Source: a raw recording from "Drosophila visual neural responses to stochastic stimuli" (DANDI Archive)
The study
The authors alter ion channel expression in single cell types of the fly motion-detection circuit and ask how input timing sets the speed tuning of the direction-selective T4 (light edges) and T5 (dark edges) neurons. CT1 is an amacrine cell that inhibits T4.

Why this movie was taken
It is one of many recordings comparing manipulated flies with genetic controls; it was not chosen for what it shows. This living female expresses RNAi against the calcium channel cacophony in CT1. Two-photon imaging (930 nm) shows T4 and T5 in the optic lobe with GCaMP6f, brighter when calcium rises. Left: fluorescence. Right: dF/F against each pixel's 25th percentile, from -100% (black) to +495% (white), so no change is dark grey. Each frame averages 4 raw frames, about 0.31 s apart, for 0 to 59.69 s at an assumed 13 Hz (a header says 3 Hz). The session included random gratings; stimulus times in this clip are unknown. Scale and orientation are not recorded. Frames were already motion-corrected; 71 raw frames with large shifts were moved back, so black margins and jumps can appear. Horizontal stripes or uniform flicker are probably stray stimulus light.

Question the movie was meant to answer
Does T4/T5 calcium change during this minute in this fly, and if so where, when and how strongly, apart from movement and stray light?

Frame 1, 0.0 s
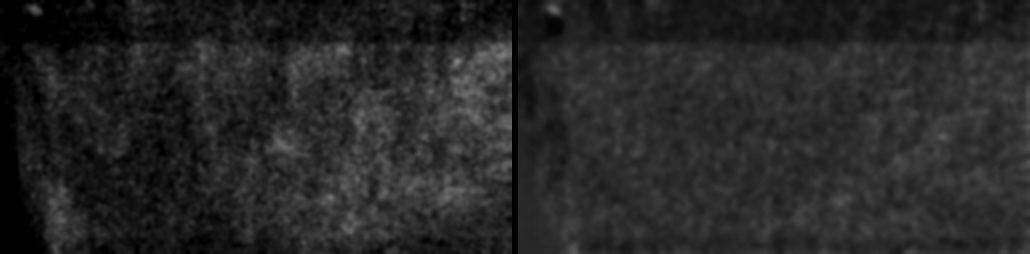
T4 and T5 are the fly's first direction-selective neurons: T4 dendrites in the medulla sample light-edge inputs, T5 dendrites in the lobula sample dark-edge inputs, and both send axons to four direction-tuned layers of the lobula plate. From other work, each T4 cell combines excitation with differently timed inhibition from neighbouring points in space, so motion in its preferred direction depolarises it and calcium enters. CT1, a GABAergic amacrine cell with locally acting terminals, supplies part of that inhibition. Cacophony is the main calcium channel driving synaptic release in flies, so its knockdown should weaken CT1 output, perhaps changing T4's response strength or speed tuning; this clip alone, without a control, cannot show that.

At the start, the T4/T5 population appears close to resting calcium. GCaMP6f reveals dim, mottled neuropil, patchily brighter in places, but dF/F is nearly uniform around zero, so those patches probably reflect denser expression or more labelled processes rather than activity. A few small spots are slightly raised, too weak in one frame to separate from noise. The darker strip along one edge and the bright-dark pair in its corner probably come from motion correction. Neurites blend together, so I cannot assign layers or separate T4 from T5.

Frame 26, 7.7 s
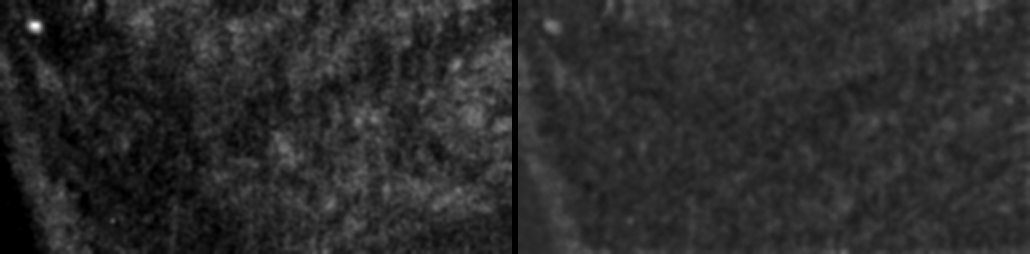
The T4/T5 population stays near its resting calcium through these first eight seconds. Its brighter patches of neuropil keep their places while dF/F remains almost flat, which strengthens the earlier view that they mark denser labelled processes, not active ones. Preferred-direction motion usually drives large calcium rises across many T4/T5 terminals, so these cells probably received no effective motion here: perhaps a blank period, or motion outside their receptive fields or in other directions. Weakened CT1 inhibition has not produced visible spontaneous bursts, although dF/F would hide a steadily raised baseline.

A compact bright body beside the neuropil, possibly a soma or neurite in cross-section, looks raised at 7.7 s, as does the oblique neuropil margin. Both look raised in nearly every view that includes that edge and disappear only when realignment cuts it off, so neither shows the rise and fall of a calcium transient. A slow change of focus or brightness at the edge, measured against a baseline taken over the whole clip, explains them better.

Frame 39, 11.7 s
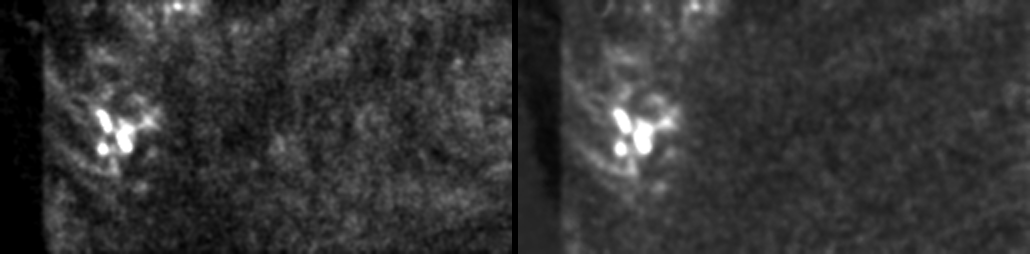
A small group of T4/T5 processes near the oblique neuropil margin probably takes in calcium abruptly, first close to the upper edge at 11.4 s and then a little deeper at 11.7 s. At 11.1 s there was only faint texture there. At 11.4 s thin curved neurites and a string of small profiles brighten; 0.3 s later four or so compact profiles beside them drive dF/F to nearly +495%. Such a rise fits GCaMP6f in strongly depolarised terminals or neurites, perhaps driven by motion within a small part of visual space. A second, weaker patch brightens at the upper edge, while most of the neuropil stays near baseline, so this is neither a population-wide response nor uniform stray light.

The first profiles light up before any large realignment, and the neuropil outside them keeps its places and fine texture through 11.7 s. Movement, sideways or in depth, is therefore the weaker explanation. Since about 9.5 s the whole field has also brightened slightly, in dim and bright tissue alike, as stray light from a brightening screen would do; a moving bright edge could explain both, but that is a guess.

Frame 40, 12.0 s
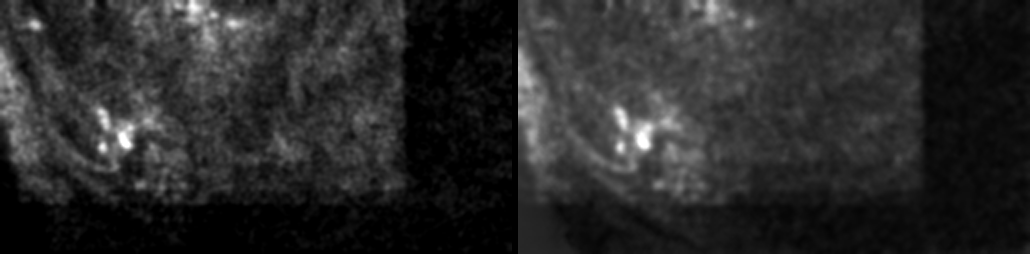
Calcium is probably already falling in the first T4/T5 processes while it rises in others farther from the tissue margin. By 12.0 s the compact profiles keep their arrangement but are dimmer, a haze of small profiles appears on their inner side, and the patch at the upper edge spreads into several spots. GCaMP6f can fall noticeably within 0.3 s, so calcium clearance fits the dimming, and the two groups could be two parts of one retinotopic map or two direction layers excited by the same stimulus.

Realignment has left broad empty margins on two sides, yet the neuropil away from the active groups keeps its places and nearly all its fine texture. The brain has therefore probably not moved far sideways or in depth; the alignment may instead have been misled by the bright profiles. The curved bands beside the margin were partly visible at 11.4 s, before those margins appeared, and may be neurites of the active cells filling with calcium. The bright strip along the margin is harder to assign. The remaining neuropil shows no comparable surge, so the response is local.

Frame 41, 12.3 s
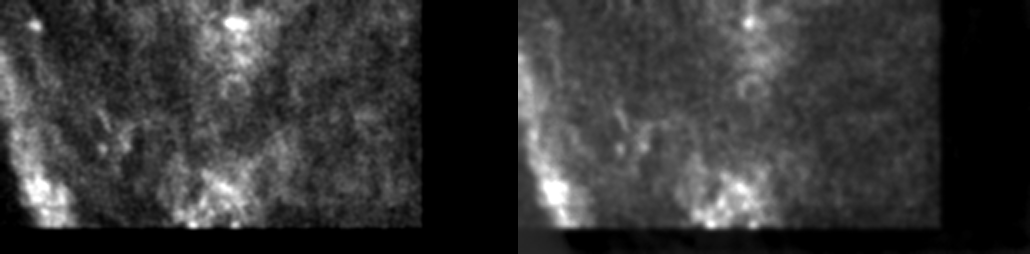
Excitation is probably passing to T4/T5 processes deeper in the neuropil, because the first group fades where it stood as new groups brighten farther from the tissue margin. At 12.3 s the compact profiles have dimmed almost to their surroundings without moving. A coarse, lumpy mass of labelled processes, with dF/F near +400%, now brightens at the lower boundary, and the upper-edge patch has advanced to a bright spot with a small ring beneath it. Two groups thus move inward together, as expected if one moving edge excites successive columns of a retinotopic map.

The ring and the dark gaps in the lower mass could be cytoplasm around GCaMP-free nuclei, or bundled neurites in cross-section; without scale I cannot tell. The strip along the oblique margin also brightens, perhaps from other active processes or scattered light. Inactive neuropil keeps its places and most of its texture despite the large realignment, so a sweep through depth is not needed, although a small axial shift remains possible. Neuropil between the groups stays well below them, so this is a local response, and it is no evidence about CT1 inhibition.

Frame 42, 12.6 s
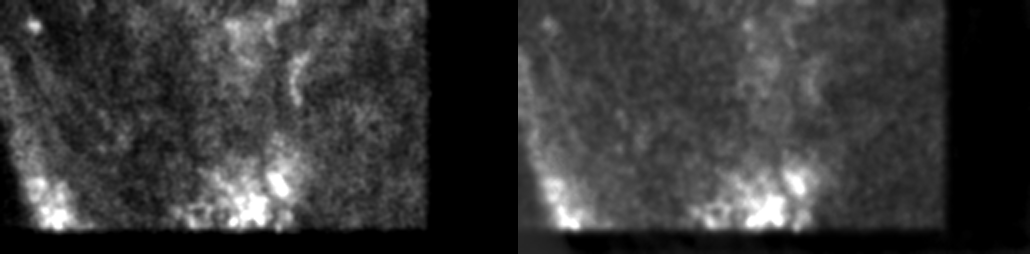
The excited zone probably moves on to the next T4/T5 processes, with calcium already falling on the side nearer the tissue margin. At the lower boundary the lumpy pattern of 12.3 s loses about a third of its dF/F, while a compact, lobed cluster and a separate short, thick profile farther from the margin saturate. The short profile may be a neurite or terminal cut obliquely. In the upper group the ring and the bright spot fade, and a thin, curved neurite brightens on their inner side. The first compact profiles have merged into the background.

Both groups therefore shift in the same direction within 0.3 s, which fits a stimulus crossing adjacent columns. Movement through depth could also exchange structures this fast, but it would have to change the active groups in order while leaving the inactive neuropil in place and recognisable. The saturation makes the true size of the calcium rise unknown. No neuropil-wide surge accompanies it; the slight haze around the active processes could be out-of-focus signal or stray light.

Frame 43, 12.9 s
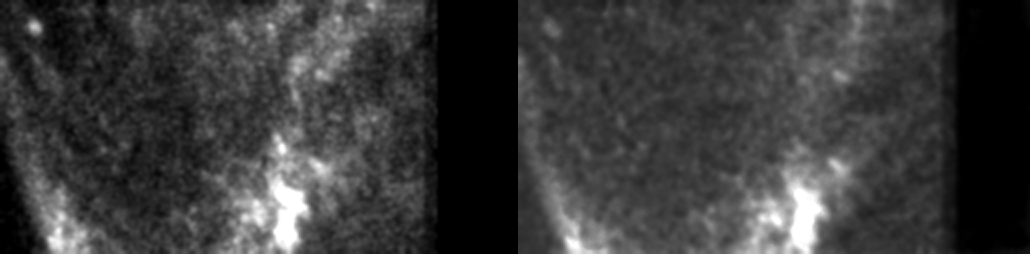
Calcium probably rises in yet another set of neighbouring T4/T5 processes as it falls in the last. At 12.9 s a thick, branched profile saturates dF/F beside the place where the lobed cluster saturated at 12.6 s; the earlier lumpy mass has fallen from nearly +400% at 12.3 s to about +110%, and two small profiles appear above the thick one. No neurite grows or rearranges this way in 0.3 s. The branched profile may be a neurite bundle or a group of large terminals.

This is the third step in the same direction since 12.0 s, as when a moving edge crosses adjacent visual columns. The upper group takes the matching step, its curved neurite giving way to a diffuse band farther from the tissue margin. Realignment restores the lower boundary and so exposes more of the thick profile, but the distant spot and the inactive neuropil stay put. A small tilt or deformation could alter some outlines; it would not readily produce an orderly sequence in two groups. Most of the neuropil remains far dimmer, so the response stays local.

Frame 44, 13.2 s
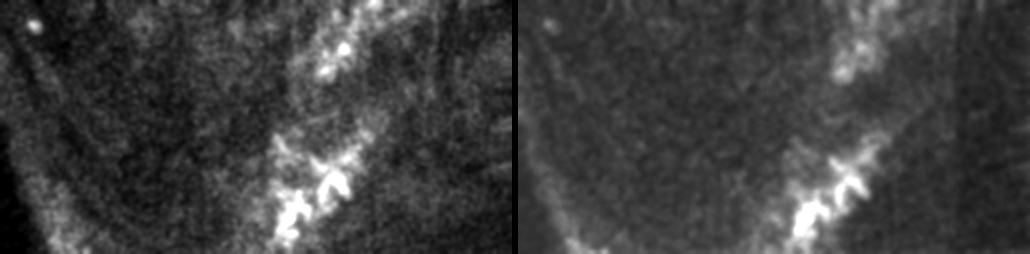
Calcium is probably rising in neighbouring T4/T5 processes one after another. The saturated signal extends along an oblique band: the thick profile of 12.9 s narrows into a forked piece, while an arched, branched profile beside it becomes bright around a small profile already visible there, with dF/F rising in 0.3 s from about +180% to +430%. Signal peaked in the lobed cluster at 12.6 s, then in the thick profile, and now also in the arch. A moving edge crossing adjacent visual columns could produce such a sequence, though the stimulus is unknown.

The wide empty margin has gone, so a large sideways correction no longer accompanies the brightness, and the two small profiles and the distant spot roughly keep their places. The sequence nevertheless continues in the same direction at much the same pace, which argues that it never depended on movement. A second patch near the upper edge brightens in step. The opposite tissue margin dims. Most neuropil stays near baseline, so any response is local; nothing here isolates CT1's effect.

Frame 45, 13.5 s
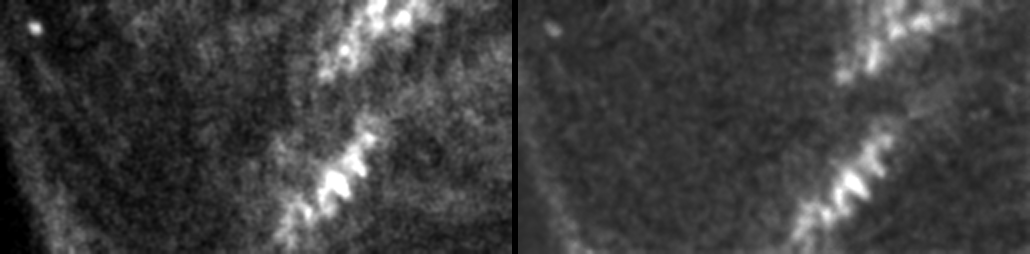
Calcium is probably passing along a row of neighbouring T4/T5 processes, falling in those that responded first and rising in those farther along. The forked profile keeps much of its outline but dims in place, the arch stays bright in the same position, and the next profiles up the oblique band brighten close to where they were already visible. With no empty margins left, this in-place exchange is hard to explain by movement.

The profiles now form a fairly regular, serrated row. T4 and T5 are repeated once per visual column, so these may be terminals or dendrites of adjacent columns, excited in turn by a moving edge; that remains a guess. A second group at the upper edge spreads into several bright profiles, its dF/F tripling in places since 13.2 s to more than +300%. It may be another part of the map or another layer.

The side branches of the arch vanish, which could mean that they cleared calcium faster or that focus changed slightly. Surrounding neuropil stays near baseline, so the response is strong but local.

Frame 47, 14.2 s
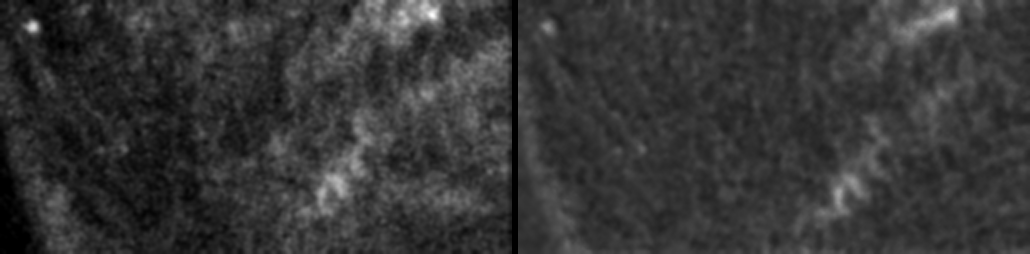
The active T4/T5 processes are probably clearing calcium as a brief local excitation ends. The serrated row fades in place: its lower end goes first, by 13.8 s, while the arch and a small profile farther along stay bright. By 14.2 s that profile is lost and the arch remains as a dim but recognisable outline, its dF/F having fallen from about +430% at 13.5 s to +175%. Such a fall over a few tenths of a second fits GCaMP6f, and the preserved shapes, steady distant spot and stable tissue margin favour calcium over movement.

The second group, at the upper edge, also dims from its lower end, leaving its far tip brightest, and a faint band appears beyond the first row. Both groups therefore shift activity the same way, completing a sweep that began beside the tissue margin at 11.4 s and crossed most of the labelled neuropil in under three seconds. One moving edge crossing a retinotopic map would do this, though that is a guess. Slight axial drift could still contribute. Most neuropil stays near baseline.

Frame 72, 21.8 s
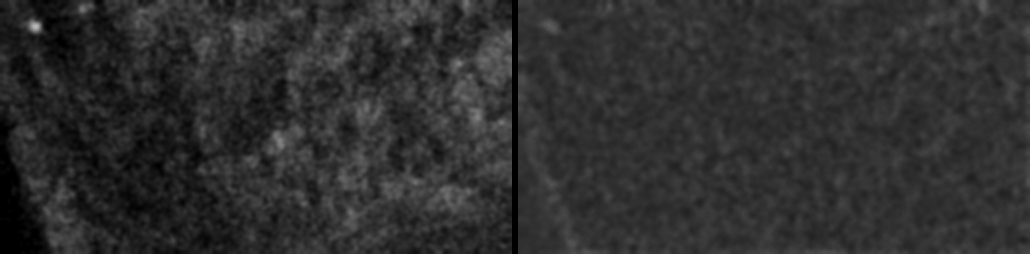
The T4/T5 processes have returned to resting calcium and stay there, so the activity was a brief episode of about three seconds rather than a lasting change of state. The arch and the upper-edge group are nearly lost by 14.8 s, little more than half a second after they were last clear, and dF/F then stays almost flat through 21.8 s. Calcium pumps and buffers probably cleared what remained once excitation ended, while GCaMP6f, dim at low calcium, let the same processes merge back into the neuropil.

The whole field does not quite return to its earlier level: it stays slightly brighter, by a similar amount in much of the dim and bright tissue and faintly in the tissue-free corner. That is what stray light from a brighter screen would do, and it need not mean raised calcium. If so, the sweep coincided with the screen brightening, as a bright edge that excites T4 would do; that is an inference. No rebound or spontaneous bursts follow, so weakened CT1 inhibition does not visibly leave these cells persistently active, though without stimulus times this says little about CT1.

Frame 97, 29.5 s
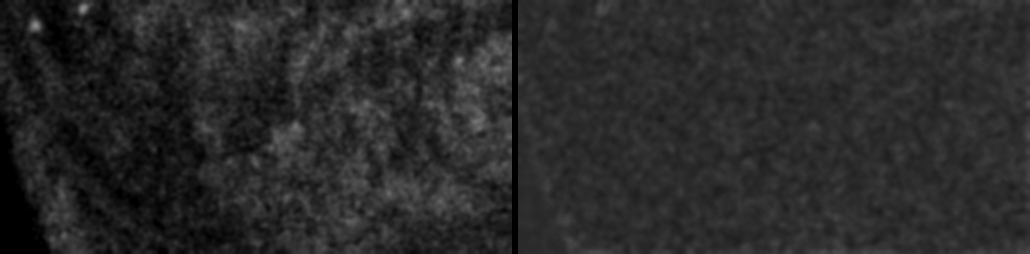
Calcium probably sweeps a second time through part of the T4/T5 population, more weakly, between 23.7 and about 25.2 s. Small branched profiles beside the tissue margin brighten first, at 23.7 s, reaching about +240% dF/F close to where the first sweep began. By 24.0 s they fade and faint profiles appear farther in; at 24.3 s fine processes in a lower patch and a compact profile near the upper edge are brightest; then a dim haze moves on through 25.2 s. The order, away from the margin in two arms, repeats the first sweep, although I cannot match single processes.

No realignment accompanies this sequence, and the tissue margin, the distant spot and the main neuropil patches hold their places, so calcium explains it better than movement. Stray light should not pick out branched processes.

The general glow of the field falls back between about 22 and 26 s. If this is the screen darkening, a dark edge may have followed the same path as the earlier bright one, exciting T5 rather than T4; that is a guess. By 29.5 s the neuropil is quiet, and nothing here isolates CT1.

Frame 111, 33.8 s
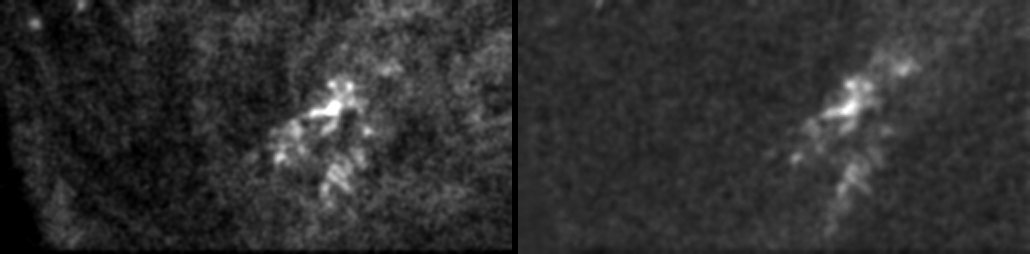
A local group of T4/T5 processes takes in calcium abruptly, with little reason to blame movement. These cells stay near rest through 33.2 s. At 33.5 s a faint oblique band of small profiles lights up on the side far from the tissue margin; by 33.8 s a branched, knobbly profile and smaller neighbours stand out in the central neuropil, with dF/F above +400% at the core. The tissue margin and the distant spots barely move, and no large realignment accompanies the rise, so calcium entry explains it better than sideways slip; a brief axial shift is still possible.

The fine branches and small swellings look like dendrites or axon terminals rather than cell bodies. They form an oblique band with a second, weaker streak below, perhaps neighbouring columns or two layers excited together, as local motion could do. The faint haze beyond the band lies where the first profiles lit up 0.3 s earlier, so calcium may be draining there. The rest of the neuropil stays near baseline. The main band lies beside the first episode's row rather than on it, so these are probably different processes.

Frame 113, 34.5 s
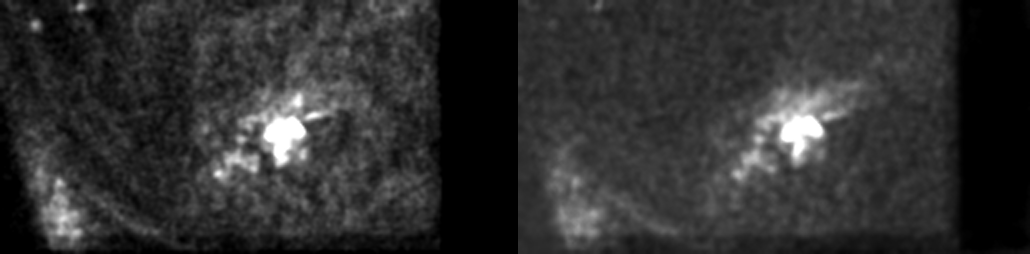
Calcium probably passes along the oblique band of T4/T5 processes toward the tissue margin. At 34.2 s two compact profiles saturate dF/F where only smaller profiles had shown, as the branched core seen at 33.8 s fades into haze and the lower streak dims. By 34.5 s the saturated profiles remain in place and have broadened, and smaller ones brighten farther along. A moving edge crossing adjacent columns could produce this order. Both earlier sweeps, near 12 and 24 s, ran the opposite way, and T4/T5 subtypes with opposite preferred directions end in different lobula plate layers (PMC7069908), so a reversed stimulus would be expected to light different processes, as this separate band suggests.

At 34.5 s a large realignment returns, and a lumpy mass and curved neurite near the margin become clear, recalling the bands at 12.0 s. The sequence was already under way before it, and the distant spots and the inactive neuropil hold their places, so the alignment was probably misled by the bright profiles; a small depth change is not excluded. The marginal structures could be active or newly in focus. Most neuropil stays near baseline.

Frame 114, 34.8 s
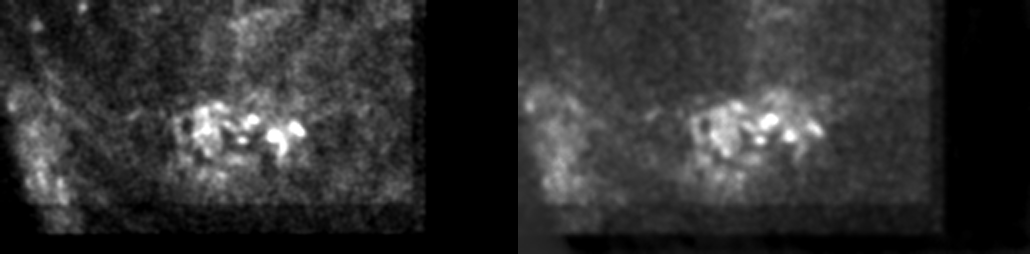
Excitation probably continues to pass through the T4/T5 processes toward the tissue margin. The saturated core of 34.5 s breaks into two compact profiles, still with a trace of its downward branch, close to where it stood; that fits calcium being cleared from part of the same arbor. Closer to the margin, several small profiles and a lumpy, bright mass appear, continuing the order seen since 33.5 s.

These newcomers do not match the faint profiles that occupied the band at 34.5 s, so they are probably further processes that have just filled with calcium. The realignment also grows, but it grows as the activity moves toward the margin, and it shrank as the first sweep moved away; this is what an alignment pulled by bright profiles would do. The inactive neuropil and the distant spots hold their places. The marginal tissue brightens and the curved neurite vanishes, so a small tilt of the focal plane may still add to the picture. The small dark gap in the mass could be an unlabelled process or a space between terminals. Neuropil away from the row shows no comparable rise, so any response remains local.

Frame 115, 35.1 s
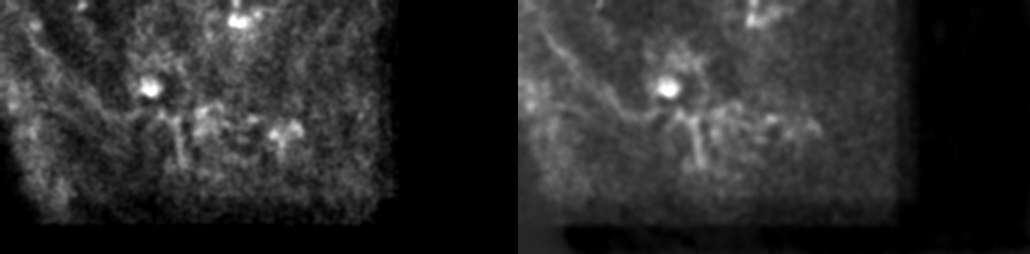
The T4/T5 processes that were active at 34.8 s are probably clearing calcium, while others nearer the tissue margin and at the upper edge become bright. The saturated pair and the small profiles beside it keep recognisable outlines in nearly the same places but fall sharply in dF/F, to less than half within 0.3 s at the core, which fits GCaMP6f decay better than movement. The lumpy mass also shrinks to faint traces where it stood, as calcium clearance would make it do.

A compact, round profile saturates where there was almost no signal 0.3 s earlier, and a long curved neurite with a downward branch emerges beside it. Thin neurites do not form that fast; they either filled with calcium or came into focus. They appear at the next place along the band, as the earlier steps predict, so calcium is the simpler reading, although realignment is large here and a small depth change cannot be excluded. The round profile could be a large terminal or a neurite in cross-section. Two separate groups are bright again, as in the earlier sweeps, perhaps two retinotopic regions or layers driven by one stimulus. Most neuropil stays near baseline.

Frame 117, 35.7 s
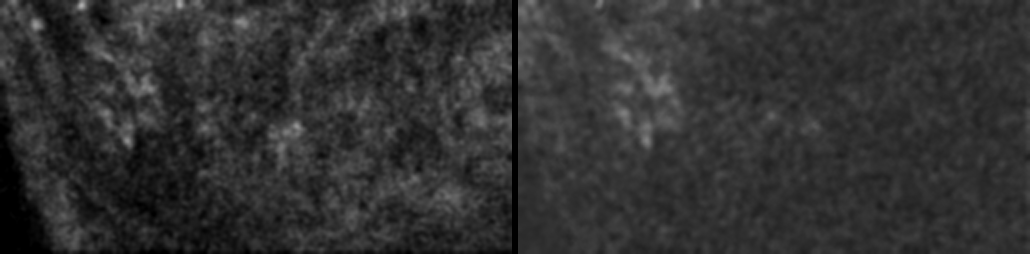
The excited T4/T5 processes are probably clearing calcium, with the last activity left in the arbor nearest the tissue margin. The round profile still drives dF/F high at 35.4 s, though it has become angular, while the upper-edge group and the processes farther from the margin have largely faded. By 35.7 s its place holds only modest signal, and the short branches that appeared beside it at 35.4 s remain, dimmer, in nearly the same positions.

That persistence matters because the large realignment has ended by 35.7 s: the raised signal outlasts it in the same processes, which favours calcium decaying in real structures. A forked profile farther from the margin also keeps its place as its dF/F falls close to the level around it. The long curved neurite mostly fades within 0.3 s while its neighbour stays bright; a thin process can clear calcium quickly, but it may also have left focus. Most neuropil is at rest, and the sequence along the band again looks local, running from its far end toward the margin.

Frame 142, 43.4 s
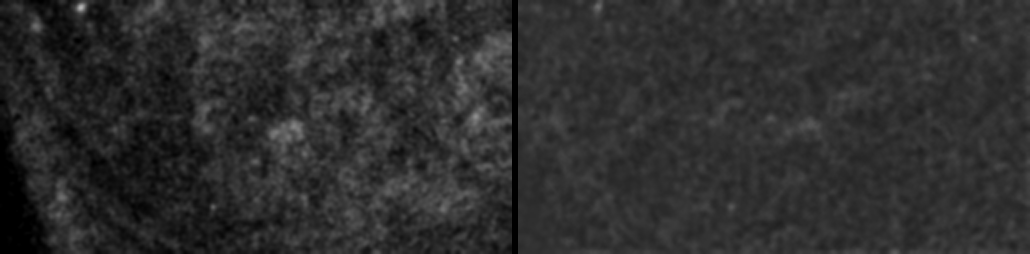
The T4/T5 processes have returned to resting calcium, ending a second strong episode of about two and a half seconds, from 33.5 to 36.0 s, much like the first. The branched arbor near the tissue margin, still raised at 35.7 s, is a faint trace at 36.0 s and lost by 36.3 s, and its place stays near baseline through 43.4 s. The margin, distant spots and central neuropil patch keep their positions, so calcium clearance is the simplest reading. As after the first episode, the whole field stays slightly brighter, by a similar amount nearly everywhere, which fits stray light from a brighter screen.

Strong local episodes separated by long quiet periods suggest occasional effective input, perhaps a stimulus crossing these receptive fields, rather than ongoing spontaneous firing. The central patch behaves differently: its dF/F sits near +55% throughout 37 to 43 s, whereas it was near its surroundings until about 21 s and only slightly raised by 26 to 33 s. So gradual a change suits a slow focus drift better than a calcium transient, though sustained calcium is possible. Silence between episodes does not show whether CT1 inhibition is weakened.

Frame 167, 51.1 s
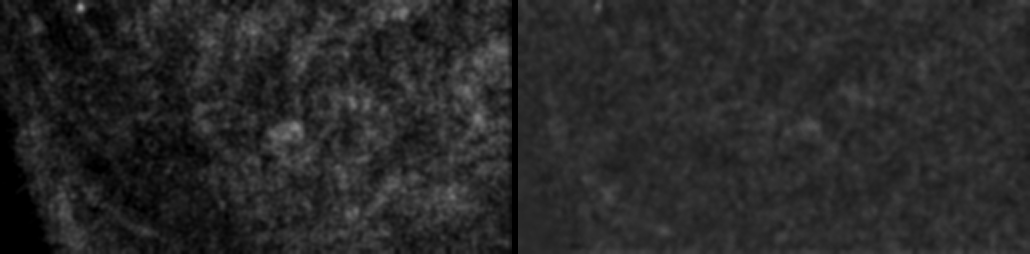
Calcium probably passes through a row of T4/T5 processes in sequence between about 45.5 and 47.5 s, then returns to rest. At 45.8 s a short, thick profile at the upper edge and an oblique band below it brighten; at 46.2 s a branch and its neighbours light up nearer the central patch; by 46.8 s the patch itself and small profiles beside it are brightest, at about +210% dF/F. They fade by 47.1 s, and separate small profiles nearer the tissue margin are raised at 47.4 s. The margin and distant spots stay put without a large realignment, so movement cannot explain the order.

The sweep runs toward the margin and passes over part of the band active near 34 s, as repeated motion across the same columns might produce, but dF/F stays well below saturation. The field's general glow falls between about 47 and 50 s, so a darkening edge that excites T5 may have followed the bright one, as near 24 s; this is a guess.

From 49.8 s the neuropil is near baseline again. A faint curved neurite near the margin, visible since about 46 s, is still present at 51.1 s, so it is no new event. CT1's contribution remains untested.

